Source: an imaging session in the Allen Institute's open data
# Visual cortex in a mouse that stopped playing: running sets the strength of the response, and the eye helps pick the cells

This mouse had been trained to lick for water whenever a picture changed. On the day of the recording it caught 2 of 340 changes. It spent the hour running, stopping and resting instead, and its eye followed a regular routine. The eye usually jumped one way when a run began, moved back when it ended, and crept slowly across the screen during each long rest.

The mouse thereby ran an experiment that nobody had planned. It showed its own cortex the same eight pictures at many positions on the retina, both at rest and on the move. Running doubled to tripled responses in primary visual cortex. Eye position helped decide which cells gave them. The surprise was where the cortex could withstand a shift of the eye. One would expect that tolerance to grow from the primary area to the next. Here it grew mainly with depth, within each area, over little more than 80 micrometres.

## The circuit and the experiment

Primary visual cortex, V1, receives signals from the eye by way of the thalamus, mainly in layer 4, and passes them up to layer 2/3. Each cell there looks at a limited patch of the visual field, its receptive field. Layer 2/3 sends much of its output to neighbouring visual areas, among them the lateromedial area, LM. Receptive fields in LM are generally larger, and LM is often regarded as an early step towards recognising things wherever they appear.

The Allen Institute imaged 527 excitatory cells in a four-month-old male mouse, using the calcium indicator GCaMP6f at about 11 frames a second. The mouse's head was fixed, but it was free to run on a wheel. Four planes were recorded together. Upper V1 (195 cells) and upper LM (154) lay about 220 micrometres down, nominally in layer 2/3. Deep V1 (97) and deep LM (81) lay just beyond 300 micrometres. That is usually near the border with layer 4, but the layers are uncertain: the deep cell bodies were a third to a half larger in area than the upper ones, more like the cells of layer 5.

Activity here means the rise in a cell's fluorescence, an indirect measure of firing, with the indicator's slow decay discounted. The glow of the surrounding axons and dendrites, called neuropil, has been removed from it.

A natural picture flashed for a quarter of a second every three quarters of a second, and repeated until another replaced it. Four percent of flashes were left out. Five minutes of grey screen came before and after the task, and a short film, shown ten times, closed the session. The mouse had been trained on other pictures. This was its second session with these, so they were still fairly new.

The cells saw the pictures well. Activity reached half its peak 80 to 130 milliseconds after a flash began, and 90% of cells distinguished among the pictures. From a single flash, the population identified the picture 96% of the time at rest and more than 99% of the time during running. Whatever kept the mouse from licking, the information was there.

## The eye jumps as runs begin and creeps through each rest

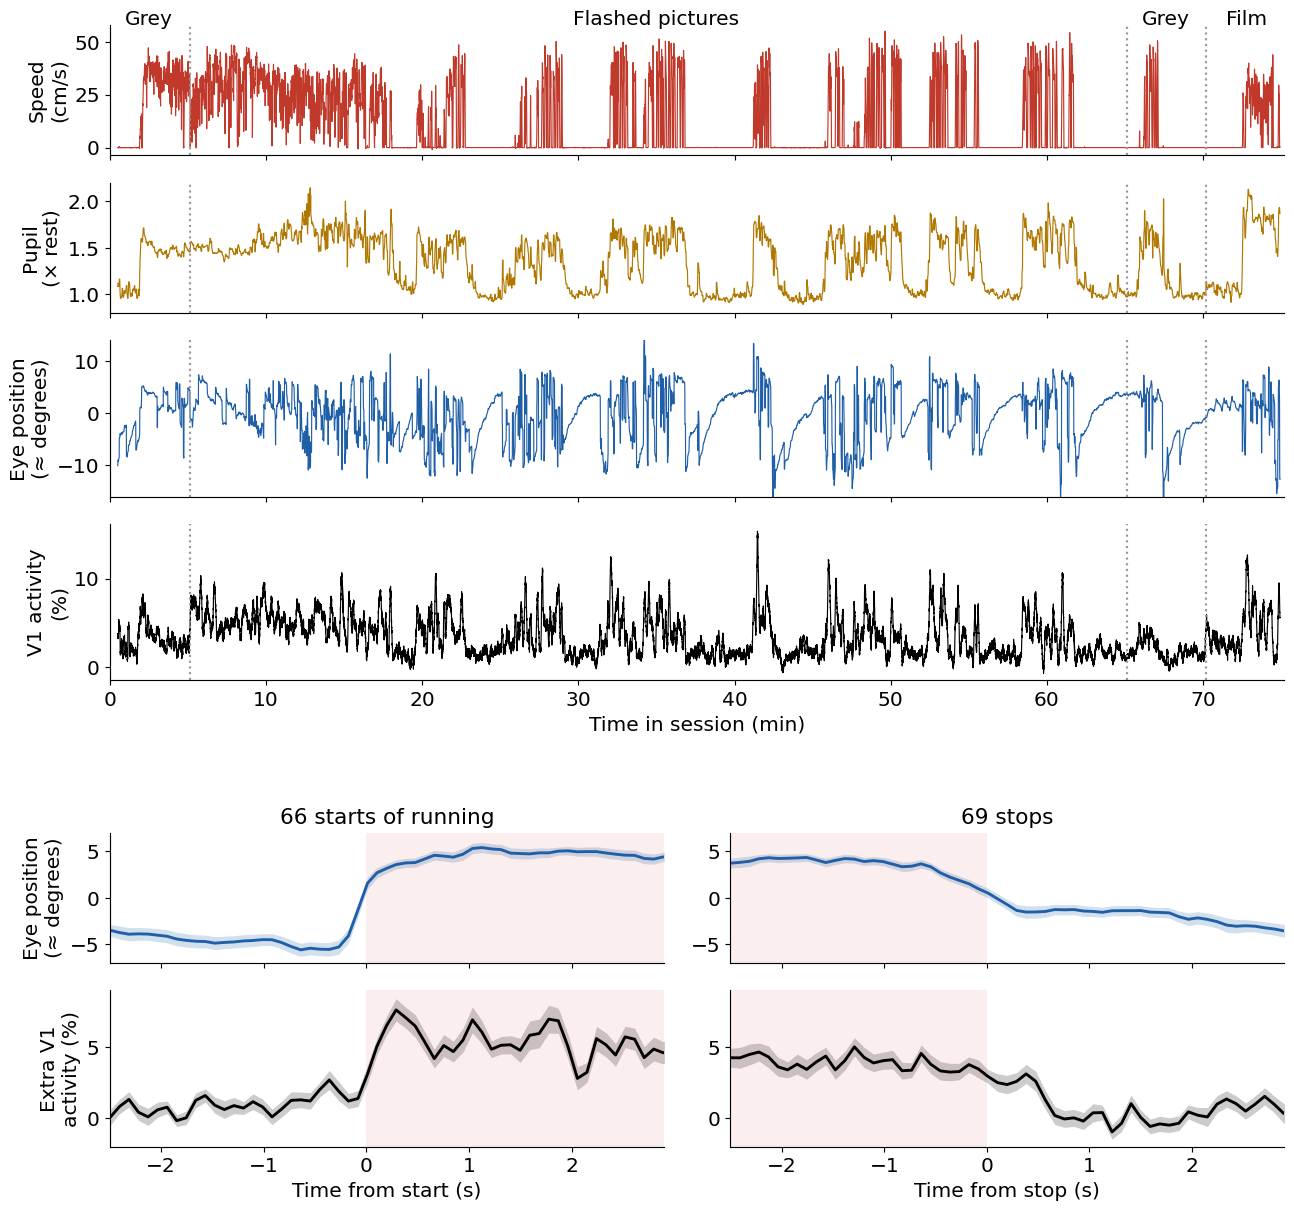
The mouse ran almost continuously for the first 13 minutes of the task. After that, clusters of short runs alternated with eight rests lasting from one and a half to four and a half minutes. The pupil was about 1.6 times as wide during running as at rest.

At 58 of 66 starts, the eye jumped horizontally in the same direction. The typical jump was about 10 degrees, and it came within roughly a tenth of a second of the first turn of the wheel. At 51 of 69 stops the eye moved the opposite way, typically by 6 degrees. These angles are estimates from an uncalibrated eye camera, so their ratios are more trustworthy than their absolute size.

A long rest began with the eye well off to one side. It then glided back by 7 to 16 degrees along a smooth, flattening curve. Across eight such glides the time constant, the time needed to cover about two thirds of the distance, ranged from 48 to 89 seconds, with a median of 61.

In head-fixed mice, quick eye movements are known to accompany attempts to turn the head (Zahler and colleagues, 2021). The jumps here may therefore belong to a change of posture at each start and stop. The glide looks like the slow relaxation of an eye that is no longer being actively held aside. Both explanations are guesses, since neither head forces nor eye muscles were recorded. The consequence is plain, though. Running and standing often gave this cortex different views of the same screen.

## Eye position helps decide which cells answer a picture

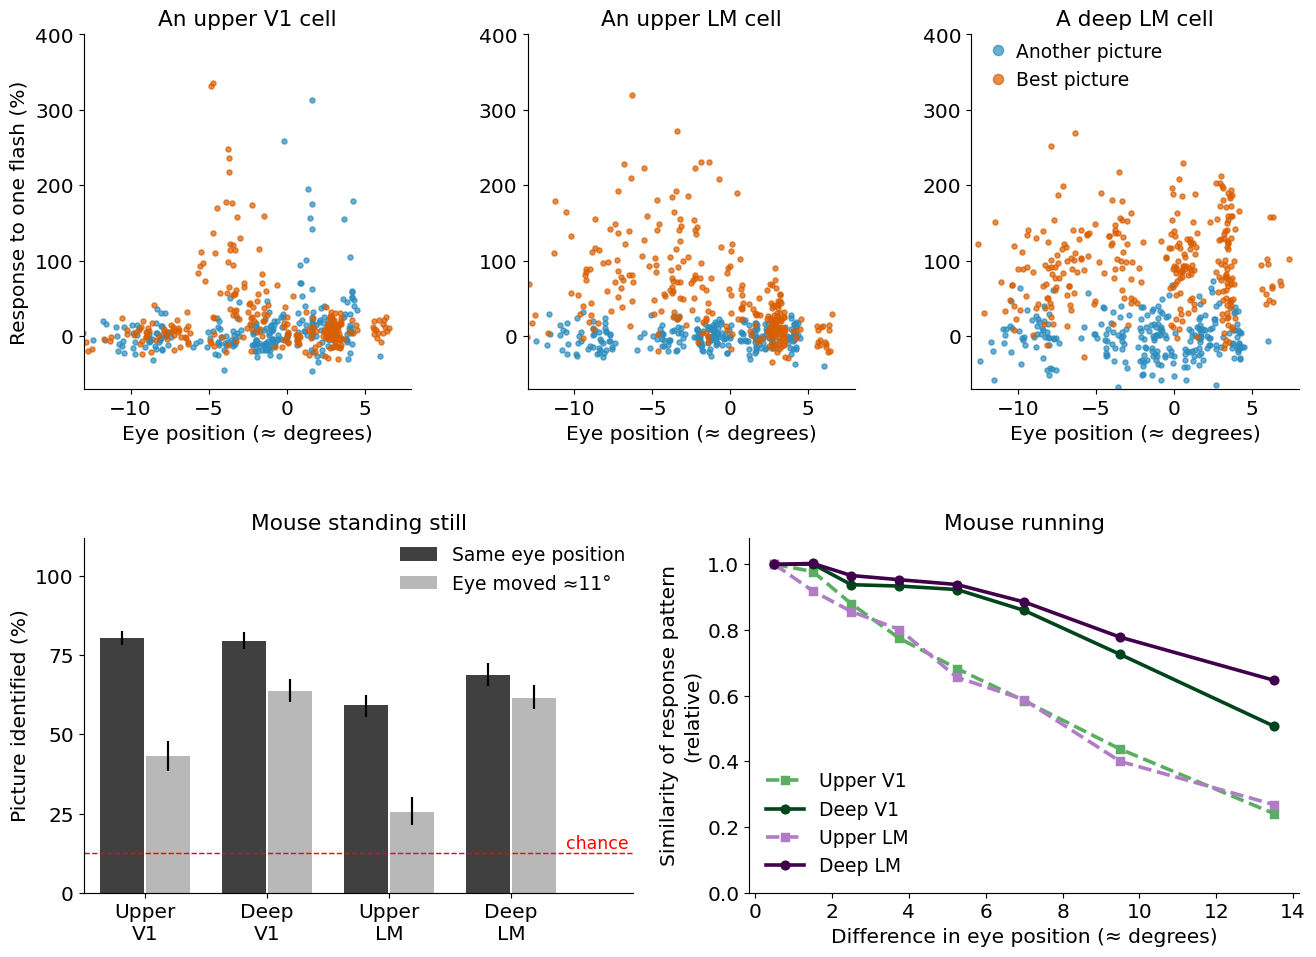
Each dot in the top row is one flash, shown while the mouse stood still. The upper V1 cell answered one picture only within a window of eye positions about 5 degrees wide. A few degrees further on, it ignored that picture and answered another. The upper LM cell responded over one half of the eye's range and fell silent over the other. To an observer who did not track the eye, both cells would seem merely unreliable.

These are unusually clear examples of something common. In about 190 of the 527 cells, eye position improved the prediction of responses beyond what picture, running and pupil size provided. That included nearly half of upper V1 cells. In that plane the picture alone predicted 5% of a cell's flash-to-flash variation, on average, and picture and eye position together predicted 8%. Both figures are low because single flashes are noisy, and part of the gain arose because the eye moved with running. Within standing or running alone, eye position added 30 to 45% to what the picture explained in upper V1, but only about 5 to 10% in the deep planes.

The dependence was strong enough to work backwards. Given the picture, the population revealed the eye's position with a typical error of 2 degrees, against 3 for a blind guess, and a correlation of 0.81 between estimate and measurement. This also worked within rest alone (0.68) and within running alone (0.77). Slow change over the session and sideways movement of the brain did not account for the effect.

The probable mechanism is simple. As the eye turns, each receptive field slides over the picture, and the cell fires when a suitable feature falls inside it. A general signal about eye position or arousal would act alike for all pictures. This one did not: the relation learned from one picture predicted eye position poorly for another, with a correlation of 0.1 to 0.2, and near zero within rest or running alone.

## Deeper cells keep the picture when the eye moves

The deep LM cell in the figure answered its picture wherever the eye pointed, and the populations differed in the same way. A readout that learned the pictures with the eye on one side could be tried with the eye about 11 degrees away, the mouse standing still in both cases. In upper V1, accuracy fell from 80% to 43%. In deep V1 it fell from 80% to 64%. In upper LM it collapsed from 59% to 26%, while in deep LM it slipped only from 69% to 61%. Guessing would give 12.5%.

Running provided a separate test. When the eye differed by 8 to 11 degrees between two showings of a picture, the upper planes of V1 and LM kept 44% and 40% of the usual similarity between their response patterns. The deep planes kept 73% and 78%. Upper LM was no more tolerant than upper V1, despite its higher place in the visual hierarchy.

There are reasons for caution. Deep cells were not indifferent to the eye, and roughly 30 to 40% showed some effect of it. During small-pupil rest, the two V1 depths differed only modestly, keeping 35% and 48% of their similarity. Deep imaging also favours bright, active cells, and these carried part of the tolerance. Among equal numbers of equally reliable cells, deep V1 kept 69% of its above-chance accuracy after an eye shift, against 49% in upper V1. In LM the figures were 61% and 35%. Selection may therefore explain some of the difference, but apparently not all.

Other work has found that responses in mouse V1 become stronger and somewhat less selective for orientation from upper layer 2/3 down to layer 4 (O'Herron and colleagues, 2020). The deep cells here, however, did not gain their tolerance by answering more pictures. In all four planes, a well-driven cell's second-best picture typically drew only 20 to 40% of its best response. A reasonable guess is that the deeper cells gather input over a wider patch, or respond to coarse features that survive a small shift. Neither would imply any advanced recognition of objects. Receptive fields were not mapped, and each plane may have viewed a different part of the pictures, so the idea remains untested.

## Running turns responses up, and a wide pupil is not enough

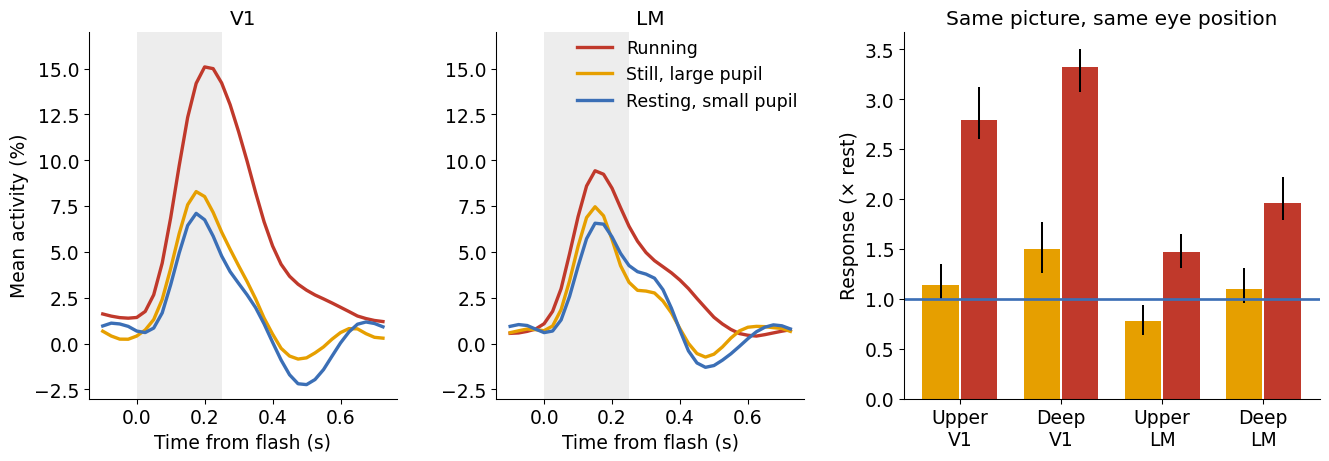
Since running moved the eye, its effect on the cortex might have been nothing more than a change of view. It was much more. For the same picture at the same eye position, activity after a flash during running was 2.8 times its resting level in upper V1 and 3.3 times in deep V1. The factors in LM were 1.5 and 2.0. They cover the whole response, ongoing activity included; the peak in V1 roughly doubled. They were similar after the long opening run had ended, so a fresh start to the session does not explain them. The final film, during which the mouse happened to start running halfway through, showed increases of 1.5 to 2.3 times.

The increase was unevenly shared. Running reliably raised the responses of 140 cells and lowered those of 17. In each plane, a tenth of the cells supplied more than half of the net increase. On a grey screen, running left the median cell unchanged. A handful of cells became very active, however, enough to triple the mean activity of deep V1 and double that of deep LM. For most cells, running amplified a visual input and did little without one, but in the deep planes part of the increase needed no picture.

The mouse often stood still with a wide pupil, which separates arousal from locomotion. In that state responses were only 0.8 to 1.5 times their resting size. Even with pupil width closely matched, running raised them by a further 1.5 to 2.5 times. Speed hardly mattered: V1 responded as strongly at 5 to 15 centimetres a second as above 35.

The timing, shown at the bottom of the first figure, also suggests a switch. V1 reached its running level within about 0.2 seconds of the wheel starting. The extra activity was gone about 0.7 seconds after the wheel stopped, while the pupil was still about one and a half times its resting width. It vanished at the 21 stops with little eye movement as well. A smaller rise came before the mouse ran. Between 0.9 and 0.3 seconds ahead of a start, the population had already made about a quarter of its eventual increase, most clearly in deep LM. This could reflect preparation, or movements that the wheel did not register, since the eye was already growing restless.

Locomotion is known to raise responses as early as the visual thalamus (Aydın and colleagues, 2018). It also recruits several kinds of cortical inhibitory cell (Pakan and colleagues, 2016). The fast switching here favours an input closely tied to movement over the slower arousal that the pupil reports, but cannot locate it. The apparent advantage of V1 over LM is less secure than the increase itself. Deep LM came close to V1 when only large, distinct calcium events were counted, and again during the film.

## Cells that act together often share the animal's movements

Cells whose responses rise and fall together across repeats of a picture are often taken to be a connected group. On average such coupling was faint here, with correlations of about 0.01 within a plane and between areas, or 0.03 to 0.06 if less neuropil is removed. Some pairs stood out, however, and did so again in separate stretches of the session.

Among the most tightly coupled 1% of pairs in deep V1, the correlation averaged 0.36. Allowing for each cell's picture-specific dependence on running and pupil reduced it to 0.14, and allowing for eye position as well left 0.13. In upper V1 the corresponding values were 0.14, 0.08 and 0.06. For the strongest pairs linking V1 with LM they were 0.13, 0.04 and 0.03. Within LM the fall was smaller, about a third in the upper plane and a half in the deep one.

Roughly half of the coupling in these apparent groups thus followed from behaviour, and three quarters of that between areas. Two cells that like the same picture, and are both amplified by running, will swell and fade together without any synapse between them. In upper V1, liking the same eye position adds a further bond. What remains, largest in deep V1, could come from local connections, common input or movements that went unmeasured.

## The cortex marks changes that the mouse does not report

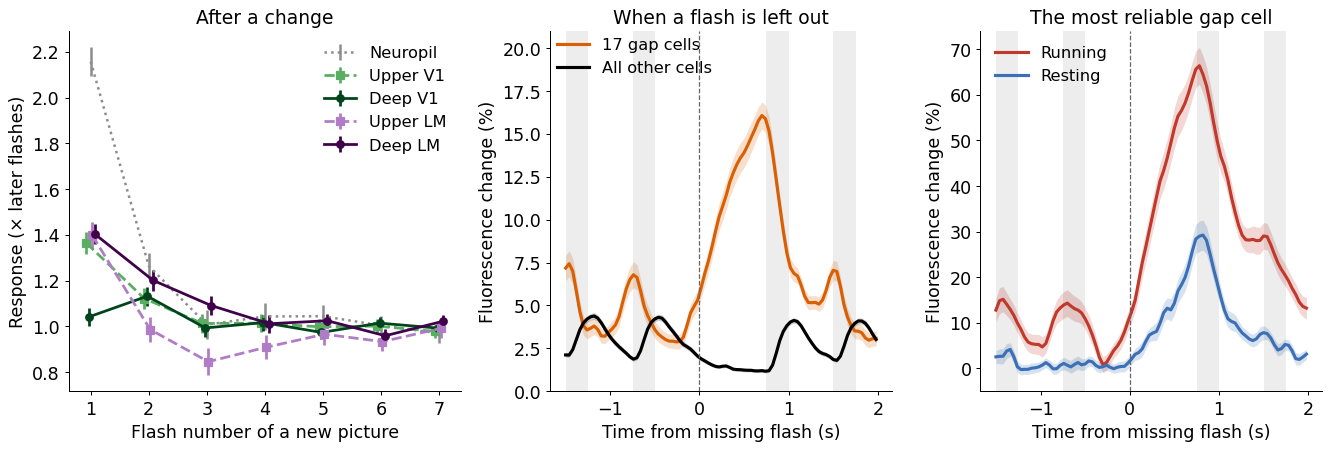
The first flash of a new picture drew about 1.4 times the response of later flashes in upper V1 and in both LM planes. Most of the excess was gone by the second or third flash. The population told a change from the preceding repeat 77% of the time, where chance is 50%, although the mouse earned water on fewer than 1% of changes.

Unlike the overall strength of the response, this proportion depended little on state. In those three planes it was 1.3 to 1.6 at rest and 1.3 to 1.5 during running. The change signal therefore needed neither a lick nor an aroused animal. That fits adaptation, in which recently used inputs weaken and a new picture arrives through fresh ones. A model built on weakening synapses has been shown to match both neural responses and behaviour in this task (Hu and colleagues, 2021).

Deep V1 adapted least. Its summed response to a change was only 1.04 times that to repeats, with an uncertainty of 0.97 to 1.12. Ten strongly driven cells, which supplied half of that plane's response, went on reporting the picture flash after flash. The other 87 adapted much like cells elsewhere, with a ratio of about 1.3. The neuropil in every plane, this one included, responded about twice as strongly to a change. The exact figures consequently depend on how much neuropil is removed. A gentler correction gives 1.4 in deep V1 and 1.6 to 1.8 elsewhere, with deep V1 still the lowest. Perhaps the ten cells receive inputs that weaken little. The calcium indicator could also hide some adaptation in very active cells.

## A few cells take over when the picture ends

Most cells peaked while the picture was on the screen. Of 341 cells with a repeatable time course, however, 52 peaked at least 80 milliseconds after it had disappeared. They made up 9% of such cells in upper V1, 16% in deep V1, and about a fifth in LM. They may respond to the picture's removal or rebound from inhibition.

When a flash was left out, most of the population simply faded. Seventeen cells, 3% of the total, climbed instead, where chance would give one or two. Eleven were in LM. Their fluorescence rose through the lengthened gap and dropped when the next picture came, marked by a grey band in the figure.

It is tempting to read this as surprise at the missing flash, but the timing argues against that. As a group these cells began to rise about 0.15 seconds before the flash was due, and they did so in ordinary gaps too. Normally the next picture cut the rise short. An omission let it continue, to about twice the level that such cells held during minutes of steady grey. The simplest account is that pictures suppress these cells and that they rebound when released, although a learned expectation of the rhythm cannot be excluded. Similar ramps are known in a class of inhibitory cells, the VIP cells, when pictures are familiar, and are rare among excitatory cells (Garrett and colleagues, 2020). Here a small excitatory minority showed them with pictures that were still fairly new.

## What this session adds

In this cortex, three influences on a visual response could be pulled apart. The picture selected the active cells, and the direction of the eye altered that selection, chiefly in the upper planes. Running scaled their responses within a fraction of a second. Repetition trimmed those responses by a similar proportion whether the mouse ran or rested.

All of this comes from one disengaged mouse, with one plane for each area and depth, and none of the mechanisms was tested by intervention. The running and change effects agree with much other work. The greater tolerance of deeper cells appeared in both areas and in both standing and running, and it is the result that most deserves a test in other animals.

